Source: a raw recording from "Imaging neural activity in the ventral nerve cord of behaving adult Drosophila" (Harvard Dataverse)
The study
The authors open the dorsal thorax of tethered adult flies so that the nerve cord and neck connective can be imaged by two-photon microscopy while the fly moves its legs on an air-supported ball.

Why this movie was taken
It is one whole trial of many, collected to assess the functional properties of DNa01, a pair of descending neurons (split-GAL4 SS00731). Left panel: x-z cross-section of the neck connective, 0.166 µm/px horizontally; vertical is depth (scale unknown; optics elongate spots). Cyan is GCaMP6s (calcium), red is tdTomato (activity-independent), white is both. Cyan rising relative to red reports calcium; shifts or changes shared by both suggest tissue motion, which is not corrected. Spots are not individually identified, may include other axons, and the fly's left and right are unrecorded. Right panel: simultaneous infrared side view, one snapshot per frame; computed yellow marks pixels that moved during that frame. It is black where video is missing (video covers 1.3-233.5 s). Steps and walking direction are not resolved. 350 frames, 0.669 s apart, 0-233.5 s, each the smoothed mean of two scans. Behaviour is spontaneous; no air puff was detected. There is no control group.

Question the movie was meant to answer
Does calcium in the labelled axons change during the trial, do the spots change together or separately, and does any change relate to the fly's movement?

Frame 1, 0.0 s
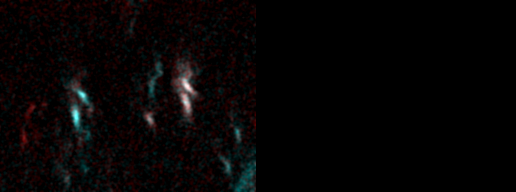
The neck connective is the fly's main cable between brain and ventral nerve cord, and DNa01 is one pair of neurons whose axons run through it, carrying brain commands to the circuits that move the legs. When such a neuron spikes, voltage-gated channels admit calcium, which GCaMP6s reports as brighter fluorescence that decays over about a second or more; tdTomato in the same axons stays independent of activity. Other work links DNa01 to steering during walking, with the left and right cells able to differ, so this trial asks whether the axons on each side are recruited together or separately, and whether that accompanies movement.

At the start, the cross-section cuts two prominent clusters of labelled processes, one on each side, which are probably the DNa01 pair, though other labelled axons may be included. GCaMP6s dominates in one cluster, while the opposite cluster shows GCaMP6s and tdTomato nearly balanced. The first axon may therefore hold more calcium, but unequal expression of the two proteins would look the same, so only change over time can settle it. Fainter profiles between and beside them are unidentified. Behaviour video has not begun, so whether the fly is moving is unknown.

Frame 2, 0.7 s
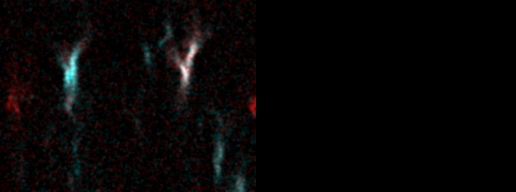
The whole neck connective moves in this interval, with no clear calcium change in either axon cluster. In under a second both clusters shift the same way in depth, and each changes from separate or kinked profiles into a forked one. GCaMP6s and tdTomato move together in both, so the tissue is being displaced and is bringing a slightly different stretch of axons into the section. It probably also moved during the scan, which would stretch and fork the profiles without any real branching.

The connective is soft and tethered to the body, so leg, neck or gut movement could all pull on it, but the behaviour video is still absent and cannot say which.

The GCaMP6s-rich cluster stays GCaMP6s-rich and the other stays near balance through this displacement. That fits a stable difference in expression or resting calcium, though 0.7 s is too short to exclude a slowly decaying calcium signal. The tdTomato-channel-only profiles at the margins show no sign of GCaMP6s, so they cannot report activity.

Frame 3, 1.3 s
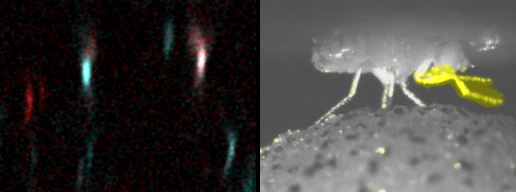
The fly is moving a pair of legs at one end of its body while the others stay planted on the ball, and the neck connective is displaced again without a clear calcium change. In this first behaviour snapshot, motion is concentrated in the raised legs, probably forelegs, and the ball shows little. That fits grooming or reaching better than walking, though one frame cannot show the action's rhythm.

Both axon clusters, the fainter GCaMP6s profiles and a tdTomato-only profile shift sideways together by roughly 2.5 µm, so the tissue moves nearly as a unit. The forked clusters become compact again, supporting distortion by motion rather than branching. The leg movement could be pulling on the connective, but neck or gut movement remains possible.

GCaMP6s still dominates one cluster while the other stays near balance with tdTomato. Relative to tdTomato it slips slightly in both, too little in one step to call a decline, and certainly not a recruitment accompanying this leg movement. The lasting asymmetry still favours a baseline difference.

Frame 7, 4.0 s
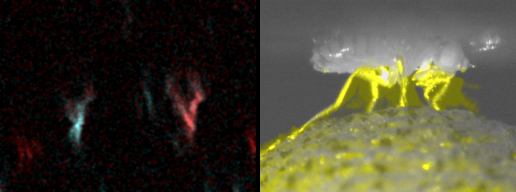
The fly switches from moving its forelegs to moving all its visible legs, while calcium in both axon clusters probably falls. Through 2.7 s only the forelegs move. At 3.3 s the planted legs join in and the ball begins to turn, and by 4.0 s ball motion is widespread, which fits the onset of walking. The connective then drops and both clusters fork again, so this motion probably pulls on the cord.

GCaMP6s weakens relative to tdTomato in both clusters by 2.7 s, before the ball moves and while the axons are still compact, so the large displacement cannot be its cause. The near-balanced cluster becomes tdTomato-dominated and the GCaMP6s-rich one moves toward balance. A shared decay from earlier activity is the likeliest reading, although a fainter outlying profile also loses GCaMP6s, so an optical change is possible. The first notes therefore mistook partly elevated calcium for baseline, but the side-to-side difference persists. No calcium rise accompanies this movement yet.

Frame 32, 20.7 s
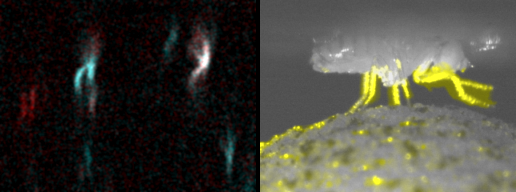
Calcium recovers in both axon clusters after the fly starts moving all its legs, but one side leads, so the pair is recruited together only loosely. The GCaMP6s-rich cluster is back near its starting level by 5.4-6.7 s, within about 2-3 s of the first leg sweeps. The other cluster is still tdTomato-dominated then and regains near balance only at 8-10 s, just as its partner sags for a second or two. Both are high through 12-18 s. The shift in ratio continues through changes of cluster shape, and the marginal tdTomato-only profile gains no GCaMP6s, which favours calcium over displacement.

The first rise follows movement onset closely enough, given slow GCaMP6s, to fit recruitment as walking begins. The later rise on the other side cannot be indicator lag alone, so its drive was probably delayed. At 18-19.4 s the GCaMP6s-rich cluster climbs further while the other dips slightly, again suggesting separate drive.

At 20.7 s the ball has slowed for one snapshot and the forelegs reach into the air, perhaps rubbing, yet GCaMP6s remains high in both. So short an interruption can be bridged by indicator decay. The connective has also shifted in depth, as it had during the earlier foreleg posture.

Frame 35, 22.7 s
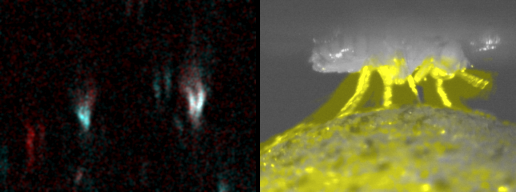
The fly goes from reaching with its forelegs to moving all its visible legs, while calcium in both axon clusters stays high and perhaps edges up in one. By 21.4 s the legs are sweeping and ball motion is broad, and both persist to 22.7 s, which fits renewed walking. GCaMP6s still dominates one cluster, at an unchanged or slightly lower level. The near-balanced cluster gains GCaMP6s in each step from 21.4 s and by 22.7 s is at its highest level so far, a modest sign of new spiking on that side. Elsewhere continued spiking, or slow indicator decay bridging the brief pause, could keep calcium up, so this bout does not show whether walking recruits the pair.

The connective lurches as the legs start moving, probably pulled by the body. At 21.4 s both clusters and a faint neighbour appear as two copies similarly separated in depth, probably because two scans on either side of the jump were averaged. This explains some of the earlier forks too. The ratios largely survive this large displacement, strengthening the case that the slower earlier changes were calcium.

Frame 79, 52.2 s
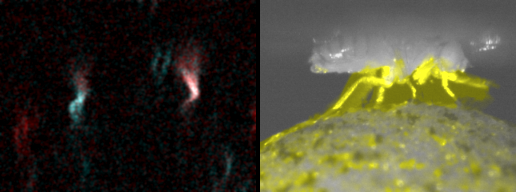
The two axon clusters now part ways: calcium falls in the formerly balanced one while it climbs in its partner, so the pair can be driven separately. The balanced cluster first falls by nearly half between 24 and 29.4 s, returns almost to balance at 34.8-35.5 s as its partner sags, and then drops again to clear tdTomato dominance through 40-48 s. Over those seconds the opposite cluster reaches one of its highest levels, so the side-to-side ratio grows to about fourfold. The faint GCaMP6s profile beside the falling cluster keeps its signal, which argues against a local optical loss. Both clusters double similarly at 42.2 s as the tissue moves, yet their ratios diverge, so displacement alone does not explain the split.

The legs sweep and the ball turns through the whole divergence, so movement alone does not set calcium in both axons. An asymmetric turning command is possible, since in other work the right-left difference in DNa01 activity follows rotational velocity during walking [PMC12778575], but walking direction is unresolved here.

Around 50.8-51.5 s ball motion nearly stops for about a second. By 52.2 s the GCaMP6s-rich cluster has lost about a quarter of its signal relative to tdTomato, while the other holds a slight recovery begun shortly before.

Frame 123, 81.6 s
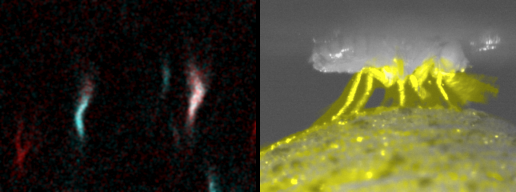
Calcium recovers in the cluster that had fallen, then falls again at the end, while its partner swings on its own schedule within continuous leg movement. The fallen cluster is still tdTomato-leaning at 56-59 s, so its gain at 52-55 s did not hold. It then climbs steadily, reaching balance around 70 s and staying near it through 77.6 s. The partner is GCaMP6s-rich at 59 s, pales by about a third at 61.5-64 s just as the other rises, and is strongly GCaMP6s-dominated again by 73-79 s. Renewed spiking in the recovering axon is the likeliest cause. By 79.6-81.6 s that axon has lost about a third of its gain in ratio, a clear new decline rather than flicker, while its partner stays high.

The fly moves its legs on a turning ball in every sampled frame, so its calcium changes within ongoing movement, as a command varying with turning or speed might produce.

At 71.6 s the connective jumps sideways by roughly 5 µm, and both clusters appear twice with matching spacing. The copies in each pair keep similar ratios, so such jolts are unlikely to explain the slower recovery.

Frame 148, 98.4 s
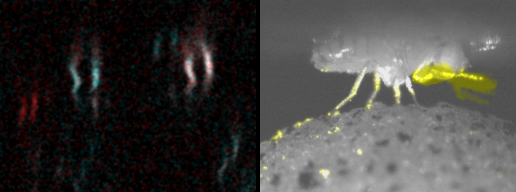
The fly ends a long stretch of leg movement on the turning ball and begins moving only its forelegs in the air, and calcium probably starts to fall in both axon clusters as it does so. Through 95.7 s its legs sweep and the ball turns, apart from one snapshot at 83.6 s when the ball is nearly still, too brief to show in the calcium.

Within this stretch the clusters trade places: over 88-91 s the GCaMP6s-rich one loses about a fifth to a quarter of its signal relative to tdTomato while the other rises to balance, and by 92-94 s both have returned. The swing lasts about four seconds and runs smoothly through compact and distorted frames alike, so flicker is unlikely and opposite changes in drive are plausible. The second cluster then gains again by 95-97.7 s.

By 98.4 s the hindmost visible legs are planted and the ball is nearly still, so walking has probably stopped. The connective shifts with this change of posture: every major profile doubles, the tdTomato-only one included, so two tissue positions have been averaged. Doubling spreads light over two copies, but GCaMP6s is lower relative to tdTomato in each cluster taken whole, so spiking in both axons has probably slowed.

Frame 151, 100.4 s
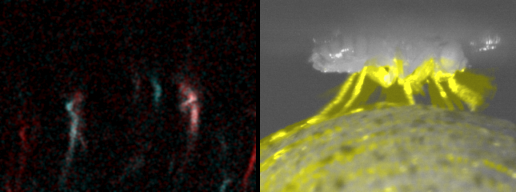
Calcium falls in both axon clusters during the pause in walking, as the GCaMP6s signal from earlier spiking decays. At 99.0 s the connective is steadier and each cluster is compact again: one still has a GCaMP6s-rich core, and the other is near balance with tdTomato. By 99.7 s the second leans toward tdTomato, and at 100.4 s its partner has paled toward balance. Each has lost roughly a quarter of its GCaMP6s relative to tdTomato over these two seconds. The faint GCaMP6s profile beside the falling cluster keeps its signal, which argues against a general optical loss, and the fall runs through compact and distorted frames alike.

Only the forelegs move in the air through 99.7 s. By 100.4 s all the visible legs sweep and the ball turns, so walking has probably resumed. The decline runs through foreleg-only movement before this restart, much as at 2.7 s, which suggests that this action does not sustain DNa01 spiking. Other recordings show DNa01 hyperpolarizing when a fly briefly stops moving [PMC12279373]. No calcium rise accompanies the restart yet, and a slow indicator response could hide new spiking. The connective already lurches in depth at 99.7 s, perhaps from foreleg or postural effort.

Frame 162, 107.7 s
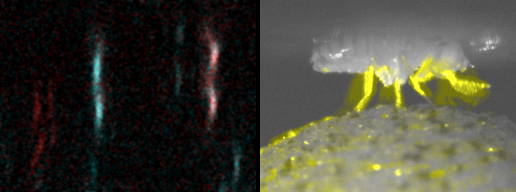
Calcium rises again in the GCaMP6s-rich axon cluster after the fly resumes walking, while its partner shows no matching recovery. The GCaMP6s-rich cluster is still pale at 101.7 s, strengthens by 103-104.4 s and peaks around 105.7 s, at about twice its level at the restart. It passes through compact frames on the way, so distortion cannot easily explain the gain, and it stays high through 107.7 s. The partner rises briefly toward balance at 101.7 s and then stays tdTomato-leaning through 107.7 s. Its fall during the pause was therefore a lasting one.

The rise builds over about five seconds after leg sweeping and ball motion return. That fits one-sided recruitment during walking, perhaps for turning, with GCaMP6s lag hiding the exact onset. One restart does not establish that link.

By 107.7 s the forelegs reach into the air and ball motion has weakened, while the other legs still move. Both clusters then appear as two copies separated in depth, each keeping its ratio, so this jolt is tissue motion, not a new calcium change.

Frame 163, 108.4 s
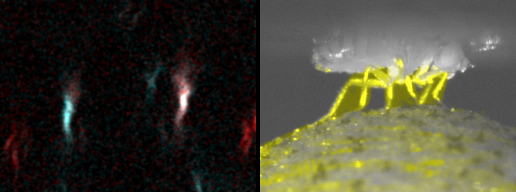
The fly returns from foreleg reaching to moving all its visible legs, with no secure calcium change in either axon cluster. The forelegs are back near the ball, the legs sweep and ball motion is broad, so walking has probably resumed or strengthened. The connective lurches again with this change of posture: both clusters, the faint GCaMP6s profile between them and the tdTomato-only profile all shift sideways by roughly 5 µm and also in depth, and another tdTomato-only profile enters the section at the opposite margin.

Each cluster's two copies collapse into one compact core with a diffuse tail, which supports the earlier reading of averaged tissue positions. One cluster remains GCaMP6s-dominated. The other looks nearer balance in its core, but its light is now concentrated and the core may be near display saturation, which hides the ratio. Taken whole, that cluster keeps almost the same GCaMP6s relative to tdTomato as before and still leans toward tdTomato, so this is not evidence of recruitment.

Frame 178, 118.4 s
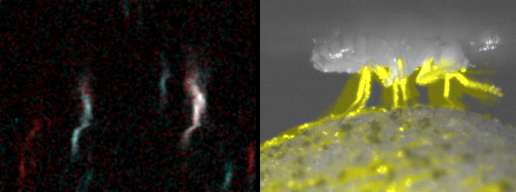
Calcium falls steeply in the GCaMP6s-rich axon cluster while the fly keeps moving its legs, so the high level reached after the last restart is not held throughout walking. That cluster pales by 109.7 s and reaches a trough at 111-113 s, at about half its level at 108.4 s. There it is hardly more GCaMP6s-rich than its partner, so the side-to-side difference almost disappears without any rest. It then climbs partway back by 117.7-118.4 s. The fall appears in compact and distorted frames alike, and the faint GCaMP6s profile near its partner keeps its signal, which argues against a general optical loss. Spiking in this axon has probably slowed and then partly resumed.

The partner leans toward tdTomato through 116.4 s, unmoved by the large fall beside it. It then brightens to near balance over 117.1-118.4 s, as the first cluster also recovers, a short shared rise.

All visible legs sweep and the ball turns in every sampled frame, with foreleg extension at 109.7 and 118.4 s, so movement alone does not predict calcium. Matching double profiles at 111.7 and 113.7 s show that the connective is still being jolted, probably by this effort.

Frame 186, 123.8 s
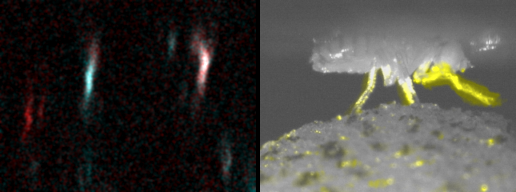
Calcium probably rises again in the GCaMP6s-rich axon cluster while its partner drifts back toward tdTomato, so the two sides diverge once more during continuous leg movement. The first cluster is still pale at 119.1 s, gains GCaMP6s by 120.4 s and stays GCaMP6s-dominated through 123.8 s. The gain survives both the doubled profiles at 120.4-121.1 s and the compact ones afterwards, so distortion cannot easily explain it. The partner's balanced core peaks at 119.1 s and then leans toward tdTomato, so its brightening at 118.4 s was not sustained recruitment.

All visible legs sweep and the ball turns through 121.8 s, so the rise begins well into this movement. That fits one-sided drive that varies within walking, perhaps with turning. By 123.1 s the ball is nearly still and mainly the forelegs move in the air, and the connective shifts in depth, probably with this change of posture. High GCaMP6s this early in the pause could be slow decay or continued spiking.

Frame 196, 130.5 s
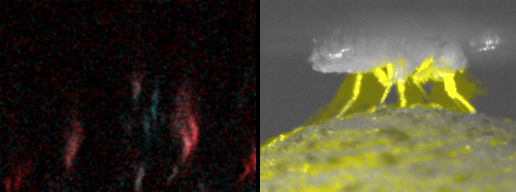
Calcium falls in both axon clusters as the fly stops walking and then stands still, the clearest shared decline so far. The near-balanced cluster is already tdTomato-dominated by 125.1 s. The GCaMP6s-rich one is fading over the same seconds, passes through balance around 125-127 s and leans toward tdTomato at 129.1 s. Between 123 and 129.8 s the first loses nearly two thirds of its GCaMP6s relative to tdTomato and the second about three quarters. Both are compact at 127.1 and 129.1 s and the faint GCaMP6s profile between them persists, so distortion or general optical loss is unlikely. Spiking has probably slowed in both, leaving GCaMP6s to decay.

The decline begins while the forelegs still move in the air, as in the pauses near 2.7 and 99 s, so that action does not keep calcium high here. With the legs at rest the side-to-side difference narrows from about twofold to about 1.5-fold. What remains could be unequal expression of the two proteins or resting calcium; what was lost reflects activity.

At 128.5 s the connective jolts, doubling the profiles, although the legs are still; gut or neck movement may be responsible. By 130.5 s all visible legs sweep, the ball turns and the connective moves sharply in depth, but no clear calcium rise is visible yet.

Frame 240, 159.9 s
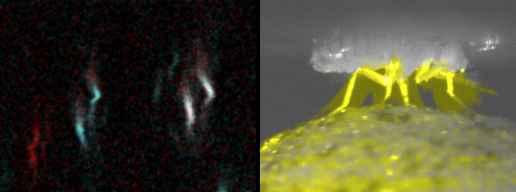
Calcium rises in both axon clusters after the fly resumes moving all its legs, but the near-balanced cluster leads and its partner follows slowly, so recruitment is shared yet far from simultaneous. Both lean toward tdTomato at 130.5 s. The near-balanced cluster doubles its GCaMP6s relative to tdTomato by 131.1-132.5 s, within about two seconds of the first leg sweeps. The formerly GCaMP6s-rich cluster stays at its resting level over those frames, so the usual side-to-side difference is briefly reversed. That cluster steps up only at 133.1-133.8 s, stays low and roughly level with its partner through about 142 s, and regains strong GCaMP6s dominance only at 147-151 s. Its partner meanwhile slips at 134-138 s, peaks near 140 s, dips at 143-144.6 s as the first cluster rises, and is balanced and bright from about 148 s. The marginal tdTomato-only profile gains no GCaMP6s, so an optical change is unlikely.

The long build-up outlasts indicator lag, so spiking probably increased during the bout. Together with the decline at rest, this links calcium to the active state, though the legs move throughout, with one near-halt of the ball at 133.8 s, and cannot explain its level moment by moment.

The brief reversal shows unequal drive, because fixed expression cannot change which side is richer. At 159.9 s jolted tissue doubles both clusters and both stay high.

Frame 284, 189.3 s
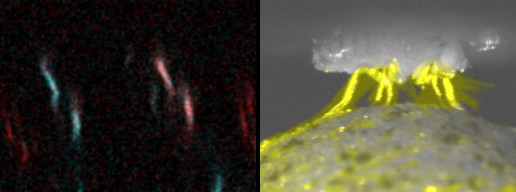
Calcium in the two axon clusters falls during a short rest, recovers when the legs move again, and then separates as the near-balanced one declines within ongoing movement. The near-balanced cluster already drops by about a quarter at 166.6 s, while the legs still move and its partner has just peaked. At 169.3-169.9 s the legs and ball are still and the profiles compact. The partner keeps a GCaMP6s-rich core at first, but over 169.9-171.3 s it falls to roughly half its level at 164-166 s, as expected if GCaMP6s decays over seconds after spiking slows. Even this pause of a second or so therefore coincides with a loss of calcium.

Both recover after the restart at 170.6 s, the near-balanced cluster first: it is at balance by 174.6 s, while its partner rebuilds only slowly through about 180 s. From then the near-balanced cluster slides, tdTomato-leaning by 184.7 s and more so by 187-189.3 s, as its partner stays GCaMP6s-dominated. At 189.3 s jolted tissue has doubled both clusters with matching spacing, yet both copies on the falling side lean the same way and both partner copies keep their GCaMP6s, so displacement or general optical loss is unlikely. Spiking has probably slowed on one side, as reduced turning drive might produce, though turning is unresolved. The legs still sweep, with the ball turning more weakly at times from 186.7 s.

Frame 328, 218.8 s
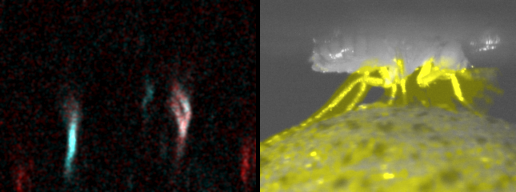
Calcium in the two axon clusters swings in opposite directions, dips in both around a short halt, and then builds again mainly in the GCaMP6s-rich one. The near-balanced cluster reaches a low at 190-191.4 s and then doubles to balance by 193-195 s, while its partner loses about a third and pales to balance. By 196.6-198 s the partner is GCaMP6s-rich again, and by 198.7-199.4 s the near-balanced cluster leans toward tdTomato once more. This resembles the opposite changes at 88-91 s, lasts several seconds on each side, and could reflect drive shifting between the axons, perhaps with turning.

At 200.0-200.7 s the fly stops: first only a foreleg moves, then the legs and ball are still. The GCaMP6s-rich cluster falls by more than a third by 200.7-201.4 s, as in the earlier pauses, with its partner already low. Both rise after the legs start again at 201.4 s. The first is strongly GCaMP6s-dominated by 208.7 s. Its partner recovers toward balance with a slight tdTomato lean, so the pair stays unequally active. A further brief paling of the first cluster at 215.4-216.8 s, during leg movement, reverses by 218.8 s.

Doubled profiles at 199.4, 204.1 and 214.1 s show continued tissue jolts, but the slower changes outlast them and the marginal tdTomato-only profiles gain no GCaMP6s, which favours spiking over displacement.

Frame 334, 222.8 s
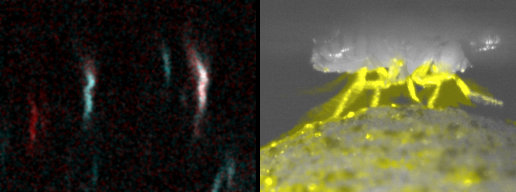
The fly keeps moving its legs but probably slows, while calcium in the two axon clusters may be converging. The GCaMP6s-rich cluster stays strongly dominated by GCaMP6s through 221.5 s, then pales at 222.1 and 222.8 s. Its partner loses its slight tdTomato lean and sits near balance in the same two frames. The opposite shifts resemble those at 89.7 and 194.0 s and could reflect drive passing from one side to the other, but two frames during tissue motion cannot establish it. At 222.1 s both clusters are split by a jolt, which thins their light, and the first is still distorted at 222.8 s.

Ball motion is broad until 220.8 s and weaker by 221.5-222.1 s, and a foreleg reaches into the air at 222.8 s as the legs sweep again. The connective shifts sideways and in depth over these seconds. A GCaMP6s profile deep at the partner's side enters the section with this shift, so displacement explains its appearance better than new activity.

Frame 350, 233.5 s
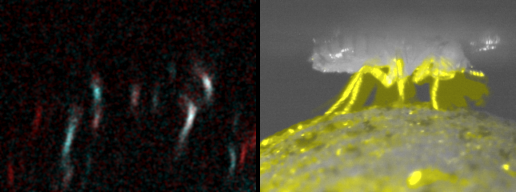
Calcium recovers in the near-balanced axon cluster as the trial ends, after a short fall in both, while its partner regains only part of its signal. The convergence suggested at 222.8 s did not hold: the partner is GCaMP6s-dominated again through 226.1 s while the near-balanced cluster slips. At 226.8 s leg and ball motion briefly weaken, and by 227.5 s both clusters are low, the first tdTomato-leaning and its partner paled by about a third. As movement strengthens the near-balanced cluster climbs quickly, regains balance by about 229.5 s and holds it through 233.5 s, in compact and doubled frames alike. The partner stays pale through 229.5 s and then gains only modestly, ending below its earlier level. Once more the near-balanced axon recovers first, as it did at 131 and 171-175 s. At 233.5 s both clusters and a tdTomato-only profile double in the same direction, so this is displacement.

Across the trial, calcium in both clusters falls around nearly every clear pause and rises again with leg movement, so the active state sets much of its level. Within movement the clusters vary separately, sometimes in opposite directions, which leg movement alone cannot explain; turning drive remains an untested explanation.

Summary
DNa01 axons carry brain commands through the neck connective to leg circuits. Spiking admits calcium, which GCaMP6s reports with a lag, while tdTomato shows where the axon is. Two main clusters, probably the pair, changed calcium repeatedly. Both fell during foreleg-only movement at 2-3.3 s and recovered after the legs began to sweep, one by 5-7 s and the other by 8-10 s. They parted at 40-48 s, when one became tdTomato-dominated as its partner stayed GCaMP6s-rich, a fourfold difference. Opposite swings followed at 61-64, 88-91 and 192-195 s. The GCaMP6s-rich cluster rose alone at 103-107.7 s, collapsed to its partner's level at 111-113 s during leg movement, and rose again by 120.4 s. Both fell together around the pauses at 98-100 and 123-130 s. In the recovery from the longest rest the near-balanced cluster led within 2 s, and its partner took until 147-151 s. Shorter halts at 169.9 and 200.7 s also coincided with a fall in the GCaMP6s-rich cluster. The connective was jolted repeatedly, often at changes of posture, doubling profiles without necessarily changing calcium.

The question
Calcium does change: at the longest rest GCaMP6s relative to tdTomato fell about fourfold in one cluster and nearly threefold in the other, while a neighbouring GCaMP6s profile kept its signal and a tdTomato-only profile stayed flat. The clusters change together around pauses and separately during movement, where their fluctuations show no consistent correlation, positive or negative. Calcium is related to movement: it falls around nearly every clear pause, and the two clusters' combined ratio follows ball motion after about 1.3-2 s (correlation near 0.6). In the next trial of the same fly, and in a trial of a second fly, both main clusters again fell at rest. Within walking the relation is much weaker. Other work shows that right-left differences in DNa01 follow rotational velocity [PMC12778575, PMC12279373], but turning is unresolved here, spots are unidentified and some pixels saturate, so steering cannot be tested.

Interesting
First, after the longest rest the usual asymmetry briefly reversed: at 131-132.5 s the near-balanced cluster had doubled while its partner had not moved. A fixed expression ratio cannot do this, so the axons are driven separately at movement onset. Part of the asymmetry may still be expression, because about a 1.5-fold difference remains at rest. I am fairly sure. Many restarts, scored for the direction of the first turn, would show whether the leading side predicts it.

Second, the clusters shift in opposite directions for several seconds at 61-64, 88-91 and 192-195 s, perhaps as drive passes between sides. I am unsure, because across all walking the two ratios are not significantly anticorrelated. Cross-correlating their difference with turning velocity would test it.

Third, calcium fell in both clusters during all three clear foreleg-only episodes (2-3.3, 98-99.7 and 123-127 s), so foreleg movement without walking probably does not sustain DNa01 spiking. My confidence is moderate; in the next trial both clusters also stayed at resting level during seconds of hindleg rubbing. Longer scored grooming bouts, with faster imaging, would separate decay of earlier calcium from low ongoing spiking.

